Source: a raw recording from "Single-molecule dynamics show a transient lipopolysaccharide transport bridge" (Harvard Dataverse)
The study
The authors film bacteria (inferred to be live Escherichia coli) by TIRF microscopy, which lights only the side of each cell next to the coverslip. One subunit, LptA, B, C, D or E, is dye-labelled. By general knowledge these proteins carry LPS from the inner to the outer membrane.

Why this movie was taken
It is one of a series with arabinose-inducible LptC(G153R), a mutant with disrupted binding to LptA, at doses labelled 0, 1, 5, 15 and 30 (concentration unknown). This is dose 5; '43min' in the file name is unexplained. Yellow to white: labelled LptC, the inner-membrane-anchored subunit (tag and dye unknown). Blue: cell bodies from one inverted phase-contrast still taken about 67 s earlier and repeated in every frame, so it cannot show change and may be offset. 150 frames, 0.10 s apart, 0 to 15.2 s, the start of a 51 s recording; no stimulus during it. Spot-rich 30.7 µm crop, 0.080 µm per pixel, smoothed, background subtracted, fixed contrast, no bleach or drift correction. Spots can vanish by bleaching, blinking or leaving the lit zone; some may be dye on the glass. Brightness and spot counts cannot be compared between movies.

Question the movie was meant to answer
How do labelled LptC molecules behave in cells with LptC(G153R) induced at this dose?

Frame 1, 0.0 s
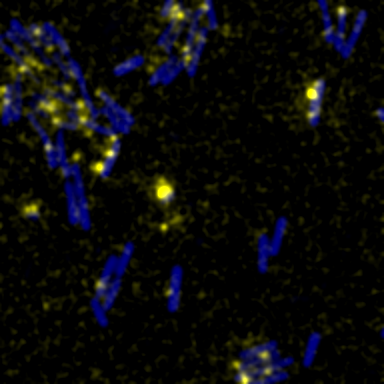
These rod-shaped bacteria, inferred to be *E. coli*, make LPS at the inner membrane and must move it across the periplasm to the outer membrane. From other work, the inner-membrane ATPase complex LptB2FG extracts LPS and passes it to LptC, which is anchored by a single transmembrane helix. LptC's periplasmic domain hands it to LptA, and LptA bridges to LptD/E in the outer membrane. An LptC docked in a complete bridge should therefore be tethered at both membranes and move little, whereas one lacking its LptA contact should be freer to diffuse in the inner membrane. LptC(G153R) weakens that contact, so inducing it tests whether bridging controls LptC mobility. Whether the dye marks mutant or normal LptC is not stated.

At this first instant, labelled LptC appears as discrete foci on some cells, especially in the crowded groups, while several isolated rods carry little or no resolvable signal. Separate foci suggest single molecules or small groups, with a weaker haze perhaps from faster or out-of-focus molecules. The brightest patch, beside a tiny body, could be several molecules, an aggregate or dye on the glass. Some foci sit just outside the rods, which the earlier, possibly offset still could explain. One frame cannot separate bridged from mobile LptC; persistence and displacement will.

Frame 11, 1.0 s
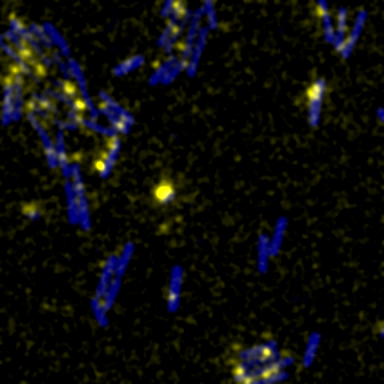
Labelled LptC now appears to show two behaviours. In the crowded groups and the V-shaped cluster, most foci change position or brightness within a few tenths of a second, and the pattern is largely redrawn by 1 s. That fits LptC sliding in the inner membrane and leaving the lit zone, as expected if its LptA contact is lost, but blinking or neighbouring molecules swapping places could look the same where foci are this dense.

A minority stays put. One focus inside the large group holds its place from the start, brightening at 0.3 s, and another persists at the end of the short rod just below that group. These could be LptC held in bridges, although a second is too short to exclude slow diffusion or dye on the glass. The patch beside the tiny body barely moves and is much brighter than the other foci, so I would not count it as a bridge. On the isolated rod, the focus near one end persists but spreads, while the one near the opposite end is lost by about 0.5 s, through movement or dye loss.

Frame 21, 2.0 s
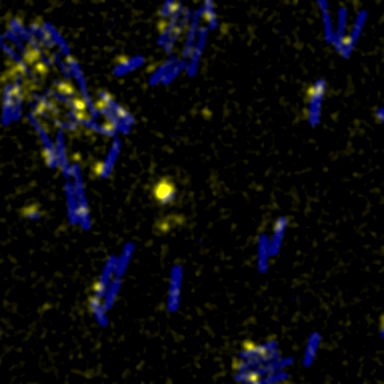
Labelled LptC still behaves as a mixture of mobile and confined molecules, and the confined class is now better supported. The focus inside the large group has stayed within about 0.1 µm of one site for 2 s. In other work, foci of a single-helix inner-membrane protein in *E. coli* diffused at about 0.2 µm²/s (PMC4276291), so a free one would probably have wandered a micrometre or so, although LptC travelling with LptB2FG could be slower. This LptC is therefore probably tethered, perhaps in a bridge, although a small aggregate or dye on the glass would also stay put. The focus at the end of the short rod also holds but dims, while the signal along that rod keeps rearranging.

Sparser cells show mobility more cleanly. In the single rod below the bright patch, the focus creeps about 0.5 µm toward the nearby cell end by 1.7 s, as slowly moving LptC would, and then only weak signal remains. The paired rods to its left were nearly dark, then gain shifting foci from about 1.4 s, consistent with LptC diffusing into the lit side, or with dyes recovering from blinking.

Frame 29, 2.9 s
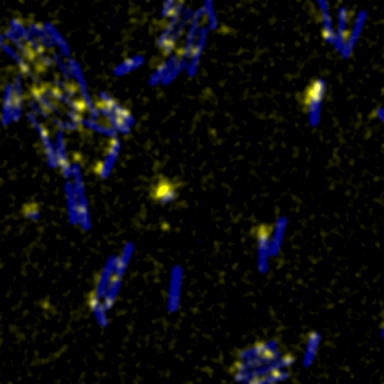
Labelled LptC stays split between a few confined molecules and a mobile majority. The focus inside the large group has now held for all 2.9 s, flickering without wandering, so tethering remains likely. The focus at the end of the short rod below also holds. It brightens again from 2.1 s, so its earlier dimming was fluctuation, not progressive loss. By 2.9 s the same rod also carries signal at its opposite end, so confined and probably mobile LptC may share one cell. A fainter spot just left of this rod is equally fixed but lies off any outlined body, a reminder that immobility alone does not prove a bridge.

In the offset pair of rods, signal moves from one cell to its neighbour. LptC cannot cross between separate membranes, so these are probably different molecules entering view or unblinking. The isolated rod brightens near one end from 2.2 s, perhaps as several LptC molecules overlap there.

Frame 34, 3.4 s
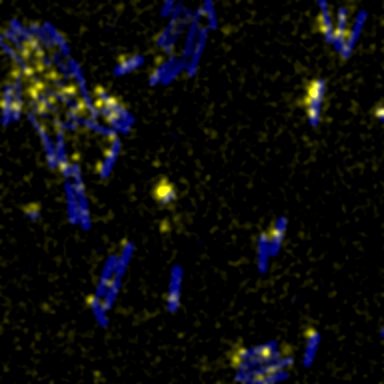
Labelled LptC keeps both behaviours, and the confined class gains candidates. The long-lived focus in the large group stays put, now for about 3.4 s, though it dims from 3.3 s. A second focus nearby, towards the group's interior, holds within roughly its own width throughout this interval, brightest at 3.2–3.3 s, and another holds at the junction with the rods below. These LptC molecules may also be tethered, but half a second is weak evidence, especially in a crowd. The short rod's end focus peaks at 3.0 s, then weakens in place.

Elsewhere the population turns over quickly. The upper group loses most of its foci, while the side cluster nearly empties by 3.1 s and regains bright foci by 3.3 s. The single rod below the bright patch, dark at first, gains LptC near one end from 3.3 s. Losses alone could be bleaching; recovery within 0.2 s better fits diffusion through the lit membrane, or blinking.

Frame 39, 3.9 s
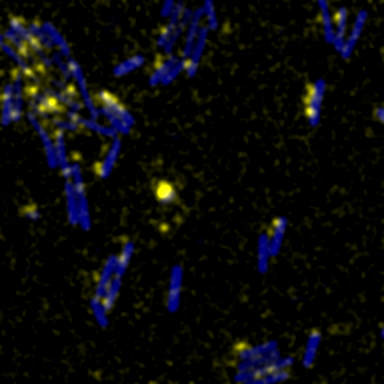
Labelled LptC remains a mixture, but its longest-held focus is now lost. The bright focus kept in the large group since the start fades in place and is gone by about 3.6 s. It does not wander off first, so bleaching of a tethered dye fits at least as well as release. Other candidates take over. The focus toward the group's interior keeps its position in every frame of this interval, and one in the group's upper part has stayed within about 0.1 µm since 3.4 s. Tethering, perhaps in a bridge, is plausible for both, though half a second in a crowd cannot settle it. The short rod's end focus also weakens but holds, while its mid-rod and opposite-end signals fade by 3.8–3.9 s, so the same cell still shows both persistent and transient LptC. The fixed off-cell spot nearby flickers in place too, which keeps dye on the glass in play.

In the side cluster, separate foci give way from 3.6 s to a band along one cell's edge, probably several LptC molecules or one moving during the exposure. On the isolated rod, the signal near one end weakens at 3.7 s, then two foci lie along the cell by 3.9 s, through redistribution in the inner membrane or different molecules unblinking.

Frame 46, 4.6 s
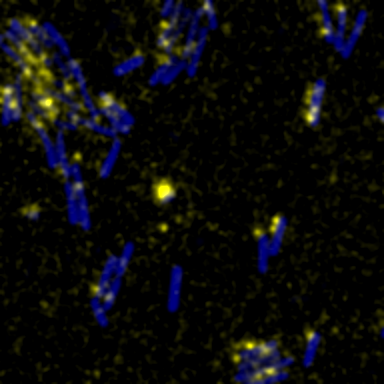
Labelled LptC keeps turning over rapidly, and one confined candidate is now lost. The short rod's end focus weakens from 4.0 s while signal appears farther along the cell, and the whole rod is nearly dark by 4.4 s. Release from a tether followed by diffusion would fit, but so would bleaching of that dye beside a separate mobile molecule. The fixed off-cell spot beside it survives.

In the large group, the brightest focus blurs at 4.0 s, re-forms roughly 0.3 µm away by 4.1 s, then stays close to there. That could be loosely confined LptC, or a neighbour replacing it, so continuous tethering is not proven.

Recovery recurs elsewhere. The offset pair is dark at 4.3 s, yet both cells carry foci by 4.6 s. The lowest cluster nearly empties at 4.0 s and refills along one side from 4.3 s, while the small lone rod regains end signal. Bleaching alone cannot do this; mobile LptC entering the lit membrane, or unblinking, can.

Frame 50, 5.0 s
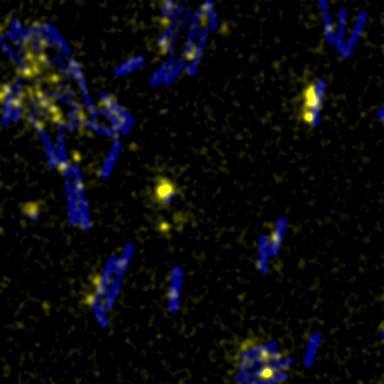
Labelled LptC still turns over quickly, while two cells now add stronger candidates for confinement. In the paired rods just below the large group, one focus keeps its place to about 0.1 µm in all five frames, brightest at 4.7 s, and in the lowest cluster a broad signal sharpens from 4.8 s into one bright focus that stays put. Tethering, perhaps in a bridge, would explain both, but such a gain in brightness suggests several molecules overlapping, or one that has slowed.

The large group's brightest focus breaks into several weaker ones by 4.7 s. Together with its earlier jump, this weakens the case for a long-lived tether there. A fainter focus in the group's upper part has meanwhile kept its place to about 0.1 µm since 3.4 s.

The isolated rod gains signal steadily from 4.6 to 5.0 s, ending with two strong foci. Several LptC probably entered the lit membrane or unblinked, though the cell settling closer to the glass could also do this. The V-shaped cluster and the offset pair lose foci, while the small lone rod only flickers, so the brightening is not field-wide.

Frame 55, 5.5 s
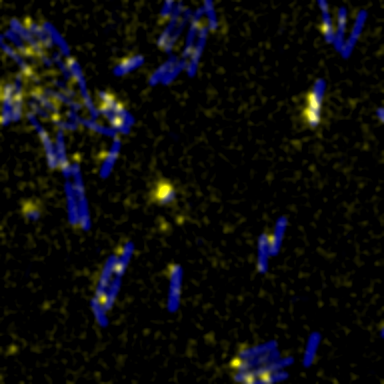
Labelled LptC still turns over quickly, and a few molecules keep their places. In the paired rods just below the large group, the focus where the cells meet holds until 5.4 s and is dimmer but still near its site at 5.5 s, with weak signal along one rod. That dip is within ordinary flicker, so it does not yet show release from a tether. In the large group's upper part, one focus has stayed within about 0.1 µm for 2 s, longer than any other LptC focus now visible on a cell, so tethering there is plausible. A spot beside the short rod, outside any outlined body, is just as fixed. The lowest cluster's bright focus dims from 5.2 s while staying within about 0.3 µm, so its peak probably included extra molecules.

The side cluster gains signal from 5.2 s, and one of its foci holds from 5.3 s, a new but brief candidate for confinement. The small lone rod and V-shaped cluster also regain LptC signal.

In the single rod below the bright patch, the focus fades after 5.4 s and another appears about 2 µm away at 5.5 s. That is too far for typical membrane diffusion in 0.1–0.2 s, so this is probably a different molecule.

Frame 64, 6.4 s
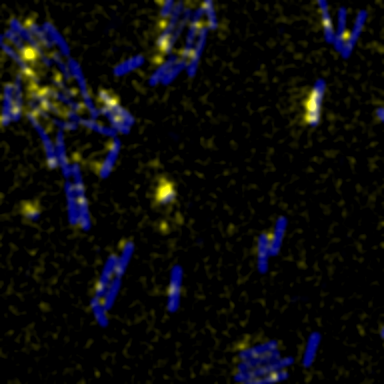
Labelled LptC stays divided between a few confined molecules and a fast-turnover majority, and the sparse cells now give a cleaner confined example. In the offset pair, one focus where the two rods adjoin stays within about 0.3 µm throughout these 0.9 s, dimming toward the end. A freely diffusing LptC would probably have strayed, so tethering, perhaps in a bridge, is plausible, though dye on the glass remains possible.

The longest hold is in the large group. A small focus in its upper part has kept its place to about 0.1 µm for 3 s at nearly steady brightness, as one tethered dye-labelled LptC would. The brighter focus just above it is sharp at 5.7 s, breaks up, then re-forms at the same site from 6.1 s, which suggests overlapping molecules or blinking there. At the paired-rod junction, a focus lingers near its earlier site until about 6.2 s. The side cluster's candidate holds until about 6.1 s, then weakens by 6.3 s, through release or dye loss.

Elsewhere, the lowest cluster loses its bright foci by 5.8 s and the small lone rod darkens by 6.3 s, while the upper group gains LptC along one side. In the single rod, signal shifts from end to mid-cell between 5.9 and 6.1 s, probably a different molecule.

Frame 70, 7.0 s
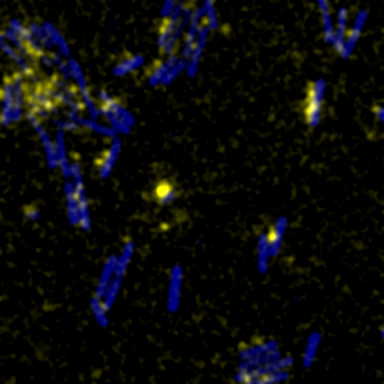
Labelled LptC keeps its two behaviours, and two confined candidates last longer. In the offset pair, the focus where the rods adjoin brightens again from 6.7 s at essentially its old site, so its earlier dimming was not final loss. After about 2 s in place, a tether, perhaps a bridge, remains plausible. The gain in brightness suggests unblinking or a second LptC joining it, and dye on the glass is not excluded.

The large group's upper bright focus instead elongates at 6.6 s and breaks into weaker signal from 6.7 s. Overlapping LptC molecules drifting apart would explain this better than one dye bleaching. The smaller focus just below it is unaffected and still sits at its site at 7.0 s, about 3.6 s after it settled there, the strongest case yet for tethered LptC.

The short rod, nearly dark at 6.6 s, gains LptC along one half from 6.7 s. By 7.0 s a second focus has appeared about 0.8 µm farther along while the first stays, so at least two molecules are in the lit membrane. The small lone rod lights briefly, whereas the single rod below the bright patch goes dark.

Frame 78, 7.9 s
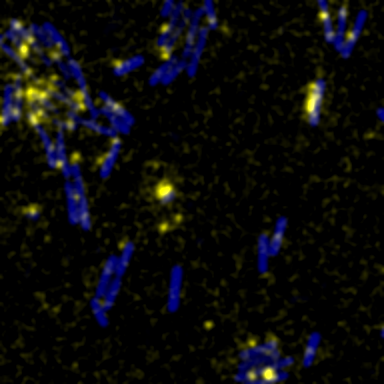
Labelled LptC keeps turning over, and one strong confined candidate now fails. In the offset pair, the long-held focus splits by 7.2–7.4 s into two about 0.8 µm apart, then dims to a trace by 7.9 s. That suggests two overlapping LptC molecules rather than one stable bridge, and I cannot tell release from dye loss. By contrast, the small focus in the large group's upper part keeps its place through the whole interval, now for more than 4 s, so a longer-lived tether remains plausible there.

Brief pauses appear too. In the side cluster, a band along one cell's edge condenses into one bright focus at 7.4–7.5 s that is gone by 7.8 s, as if mobile LptC slowed or several coincided. The short rod's focus holds from 7.3 to 7.5 s, then broadens and weakens. The lowest cluster keeps a bright focus at one site from 7.3 to 7.9 s, perhaps tethered LptC.

The isolated rod resolves into separate foci at 7.3 s, then blurs again, confirming several LptC molecules there. A new fixed spot away from any outlined cell lasts from 7.3 s, so dye on the glass can mimic tethering.

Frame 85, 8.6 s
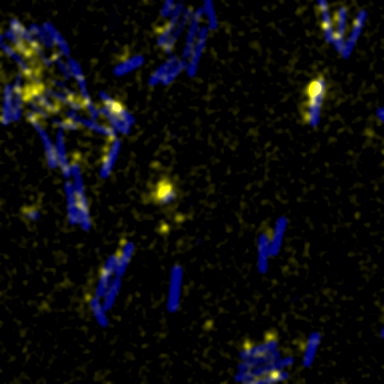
Labelled LptC still turns over quickly, but the side cluster now holds a clear confined candidate. A focus there sharpens at 8.0–8.1 s and stays within about 0.3 µm through 8.6 s, unlike the burst at 7.4–7.5 s that was soon gone. An LptC captured in a bridge would fit, but so would several molecules overlapping or a small aggregate.

In the isolated rod, a long band weakens into separate foci by 8.1–8.2 s, then LptC signal builds strongly near one end from 8.3 s. The rod's total signal doubles by 8.6 s while its other half does not dim, so molecules already lit did not simply gather there. More LptC probably entered the lit membrane or unblinked, and the end settling onto the glass could add to it.

The lowest cluster's focus dims at 8.4 s as its peak moves, ending about 0.6 µm away by 8.6 s, which argues against one stable tether there. The short rod darkens, then regains LptC along its length from 8.5 s. The single rod below the bright patch stays dark, consistent with few or bleached labels. Two off-cell spots beside the bright patch stay fixed, so dye on the glass remains a concern.

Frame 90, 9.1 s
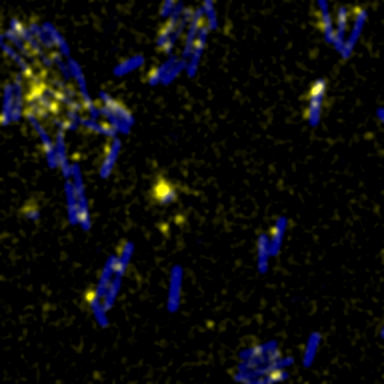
Labelled LptC keeps exchanging quickly, and the side cluster's candidate fails. Its focus dims from 8.7 s and spreads into a band along one cell by 9.0 s, about 0.7 s after it appeared. That looks more like LptC released from a brief hold, or overlapping molecules separating, than one dye bleaching.

In the paired rods just below the large group, the main signal shifts nearly 1 µm toward one end between 8.7 and 9.1 s. A mobile inner-membrane protein could do this, but two foci at 8.9 s allow a second molecule. The isolated rod's end focus steadily dims, through LptC dispersing, bleaching or tilting away, while the upper group and offset pair gain foci.

The lowest cluster still holds a focus near the site taken at 8.6 s, flickering but returning by 9.1 s, so tethering there stays possible. Another focus brightens in place at the edge of the lower-left pair. Signal lies about 0.4–0.5 µm to the same side of the outline on most cells, so allowing for that offset of the still, this is probably LptC in the cell rather than dye on the glass.

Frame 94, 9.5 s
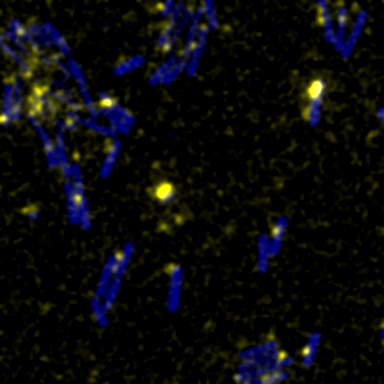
Labelled LptC keeps alternating between spread-out and briefly localised states. In the side cluster, the band along one cell's edge condenses from 9.2 s. Its peak shifts roughly 0.5 µm toward that cell's end by 9.4 s and is a bright focus there through 9.5 s. Mobile LptC slowing or being captured would fit, but so would several molecules coinciding.

In the paired rods just below the large group, LptC signal at one end fades, spreads at 9.3 s and re-forms about 1.4 µm away by 9.5 s. That is fast for one inner-membrane protein, so two molecules are likely.

The lone rod beside the lowest cluster, dark at 9.1 s, gains a focus that keeps its place from 9.2 s, a new but brief tethering candidate. The lowest cluster's own focus broadens and dims at 9.5 s, after about 1 s in place. The isolated rod's end focus is bright and broad again, so its earlier dimming was fluctuation, not lasting loss.

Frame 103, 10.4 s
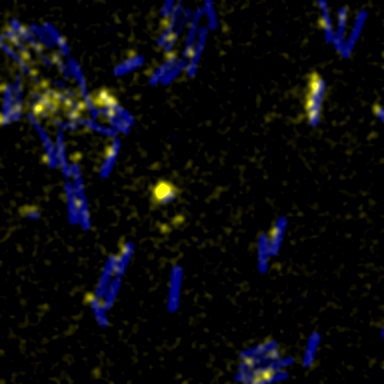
Labelled LptC keeps redistributing quickly, while some molecules hold for a second or longer. In the isolated rod, the bright end signal is joined by signal along most of the cell by 9.6–9.8 s, which resolves into separate foci from 10.0 s. The end does not dim as the rest lights up, and the rod's total nearly doubles from 9.4 to 9.6 s. LptC spreading from that end therefore cannot explain it; new molecules entering the lit membrane, unblinking, or the rod settling flatter on the glass can.

The side cluster's focus stays within about 0.2 µm through 10.2 s, despite blurring at 9.6 s, then is joined by neighbouring foci at 10.4 s. In the offset pair, another focus holds near its site for all 0.9 s. Either could be LptC tethered in a bridge, or overlapping molecules. In the large group, the small upper focus, fixed since about 3.4 s, shifts about 0.3 µm from 9.5 s and is gone by 10.0 s, as if LptC were released after 6 s, or a neighbour replaced it. The lowest cluster's focus holds from 9.7 to 10.3 s, then broadens.

The lone rod's candidate fades by 9.8 s without lasting recovery, and the paired rods' focus nearly vanishes by 10.0 s, through release or dye loss.

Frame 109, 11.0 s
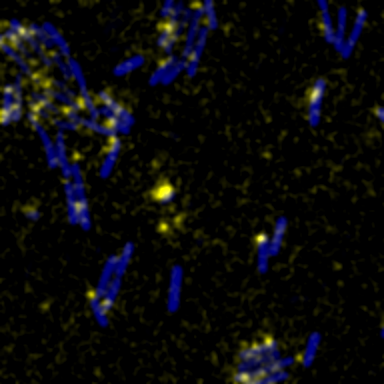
Labelled LptC in the side cluster separates into a fixed and a mobile part. The bright patch resolves at 10.5–10.7 s into two foci, one staying within about 0.1 µm of the site held since 9.4 s while the other drifts away. They blur together at 10.8 s. The drifting one is then lost, while a dimmer focus remains at the fixed site to 11.0 s, beside a weak band along the cell. One tethered LptC joined for a while by mobile ones would fit, so a stable bridge there stays plausible.

The isolated rod goes from signal along most of its length to one bright end focus by 10.6 s, which holds until 10.8 s and then dims. Its total signal falls by more than half, so most LptC left view, bleached or blinked off rather than gathering at that end; tilt is also possible.

The offset pair's candidate fades by 10.6–10.7 s, and a different focus strengthens at the neighbouring rod's end by 11.0 s, necessarily a different molecule if it belongs to that cell. A V-cluster tip focus holds from 10.6 to 10.9 s, another short pause. The off-cell spot beside the short rod outlasts all of these, so immobility alone does not identify a bridge.

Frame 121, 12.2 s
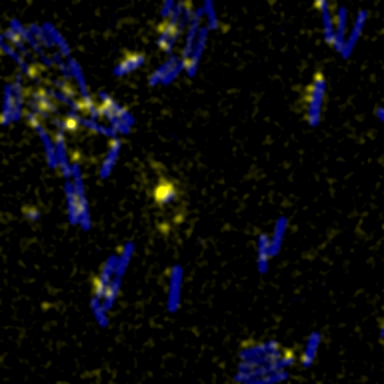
Labelled LptC keeps alternating between spread and briefly localised states, and the small lone rod beside the groups shows this most cleanly. This cell, dark at 11.0 s, gains weak LptC signal by 11.2 s and two foci by 11.4 s. One bright focus dominates near mid-cell at 11.8–12.1 s, then signal spreads along the rod by 12.2 s. Mobile LptC slowing together and dispersing would fit, but so would unblinking or tilt toward the glass. The return argues against bleaching alone.

The side cluster shows two strong foci at 11.2 s. One sits at the site held since 9.4 s and stays there, dimmer, through this interval, nearly 3 s in all, so LptC tethered in a bridge is plausible; the other wanders within about 0.6 µm. In the large group, a focus gains brightness from 12.0 to 12.2 s, too brief to call a bridge, while another relights from 11.9 s within about 0.3 µm of the site occupied during the first 3.4 s, as if LptC were captured there again.

The isolated rod nearly darkens at 11.4 s, shows two foci at 11.6 s and relights near one end by 12.2 s. The offset pair loses its end focus. The off-cell spot near the short rod remains fixed.

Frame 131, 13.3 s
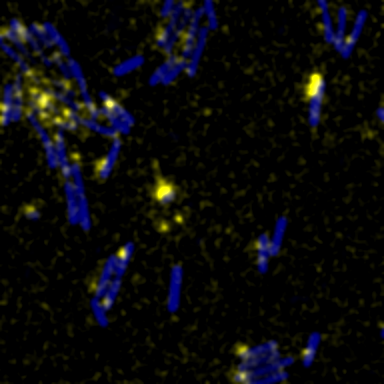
Labelled LptC keeps redistributing, and the isolated rod shows the strongest end signal. Separate foci spread along it to 12.8 s, then its signal brightens near one end from 13.0 s and becomes a very bright, elongated patch by 13.3 s. The other end dims only slightly and the rod's total rises by over a third, so newly lit LptC accounts for most of the patch, through entry into the lit membrane, unblinking or tilt; one bridge could not.

The short rod loses its end focus by 12.4 s, goes dark, then gains LptC near the opposite end at 13.0–13.1 s before that signal broadens, probably different molecules. The large group's bright focus dims after 12.5 s while the nearest peak lies progressively farther away, about 0.8 µm by 13.1 s. Slow diffusion or replacement by neighbours fits better than a fixed tether.

Two longer holds remain. The side cluster's focus, dimmed but present at 13.1 s, has kept to within about 0.2 µm of one site since 9.4 s, nearly 4 s, which is long for freely diffusing LptC. A rod-end focus in the cluster beside the dark single rod holds from about 12.4 s. Both are plausible tethers, but fixed off-cell spots last as long.

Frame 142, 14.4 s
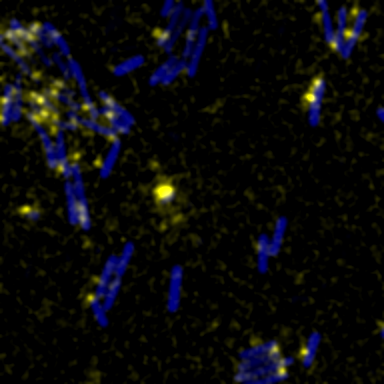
Labelled LptC keeps turning over, and one of the two longer-held candidates now fails. In the cluster beside the dark single rod, the rod-end focus fades by 13.5 s. In the side cluster adjoining the large group, the held focus dims but stays at its site in every frame, now for 5 s, while a second site about 1 µm away brightens to 14.2 s. Both sites are lit together from 13.7 s, so these are different molecules, and the first remains the best candidate for LptC tethered in an LptA bridge, with a small aggregate or trapped dye as alternatives.

A newer candidate is the focus at the junction below the large group, which stays within about 0.3 µm from 13.5 to 14.4 s. A bridge is plausible, but so is slow diffusion or aggregation. The isolated rod's end patch shrinks, dims, relights as a band at 14.2 s and splits into two foci, so several LptC molecules rearranged there.

Signal sits about 0.4–0.5 µm to the same side of most sparse rods, so the still is offset and edge foci are probably cellular. The fixed spot left of the short rod lies off any cell even after allowing for this.

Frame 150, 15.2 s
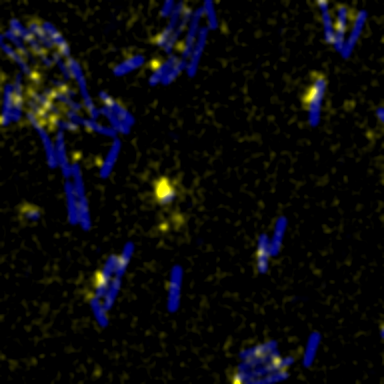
Labelled LptC ends the recording's first 15 s still turning over quickly, with both brief and longer holds. The candidate at the junction below the large group fades by 14.7–14.8 s. The focus on the lone rod beside the lowest cluster lasts to 14.9 s and is gone by 15.1 s, through release, blinking or bleaching. The side cluster's focus is still at its site at 15.2 s, after nearly 6 s within about 0.2 µm, the clearest sign of a long-lived tether, though trapped dye is not excluded. A focus in the large group's upper part brightens in place from 14.7 s and persists to 15.2 s, another possible tether.

On the isolated rod, LptC forms a band at 14.7 s, peaks at one end, then concentrates nearer mid-cell by 15.1 s, so several molecules rearrange there.

Beside the short rod's end, a focus that the offset of the still places on the rod vanishes at 15.0–15.1 s and returns at its site by 15.2 s. Blinking of a held LptC would do this, so some rapid recoveries elsewhere may be blinking too. The off-cell spot nearby stays lit throughout.

Overall, mostly mobile LptC with a held minority is compatible with weakened LptA binding, but attributing it to LptC(G153R) needs tracking and the other doses.

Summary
LptC, held in the inner membrane by one helix, passes LPS from LptB2FG to LptA, which bridges to LptD/E. A bridged LptC should be nearly fixed, while one that has lost LptA should diffuse. Over 15.2 s, most labelled LptC turned over quickly: fluctuations on the cells kept only about 44% of their 0.1 s correlation after 0.5 s, and 20% after 1 s. Total signal on the cells fell by under 10%, so bleaching cannot explain most losses; movement or blinking can.

A minority stayed put for seconds. One large-group focus held from 0.0 to 3.4 s and vanished in place. A second held from about 3.4 to 9.4 s, and one in the side cluster from 9.4 s to the end, each within about 0.1–0.2 µm. Shorter holds also occurred: the offset pair's focus stayed from 5.0 to 7.1 s before splitting, and one below the large group from 13.5 to 14.4 s. The isolated rod alternated between bands, separate foci and bright end patches. Some apparent movement was probably blinking or different molecules.

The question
The movie answers this partly. At dose 5, labelled LptC looks like a fast-changing, probably mobile majority plus a minority held for about 0.5 s up to at least 6 s. Turnover shows at 0.0–1.0 s and 4.3–4.6 s, and long holds at 0.0–3.4, 3.4–9.4 and 9.4–15.2 s. The long holds are what tethering, perhaps in a bridge, would give.

It does not show that LptC(G153R) causes the mobility. Two movies of the same series without arabinose, and one at dose 15, give the same turnover rate (41–47% at 0.5 s), although a twofold change would have been clear. That measure ignores permanently fixed molecules and mixes motion with blinking, so it does not exclude a change in the bridged fraction. The label could also mark either LptC form. Single-molecule tracking across doses is needed.

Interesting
The isolated rod stays richly labelled, while the single rod below the bright patch is nearly dark in most frames. Cells may differ in LptC amount, labelling or contact with the glass. I am confident of the difference but not its cause. Counting dyes per cell beside a uniform membrane marker would test it.

In the isolated rod, LptC signal repeatedly peaks toward one end (8.3–8.6, 10.6–10.8, 13.0–13.3 s). This is not mainly lit LptC gathering: the rod's total doubled in the first case, halved in the second and rose by over a third in the third. Entry from the unlit membrane, unblinking or tilt is more likely; my confidence is moderate. Simultaneous imaging of a membrane dye would separate tilt from the others.

Two tiny bodies keep LptC signal at nearly fixed sites throughout, one of them very bright. They could be minicells, upright rods or debris carrying aggregated protein or dye. I am confident of the persistence and unsure of the identity. DNA and membrane stains, z-stacks and an unlabelled-strain dye control would help.

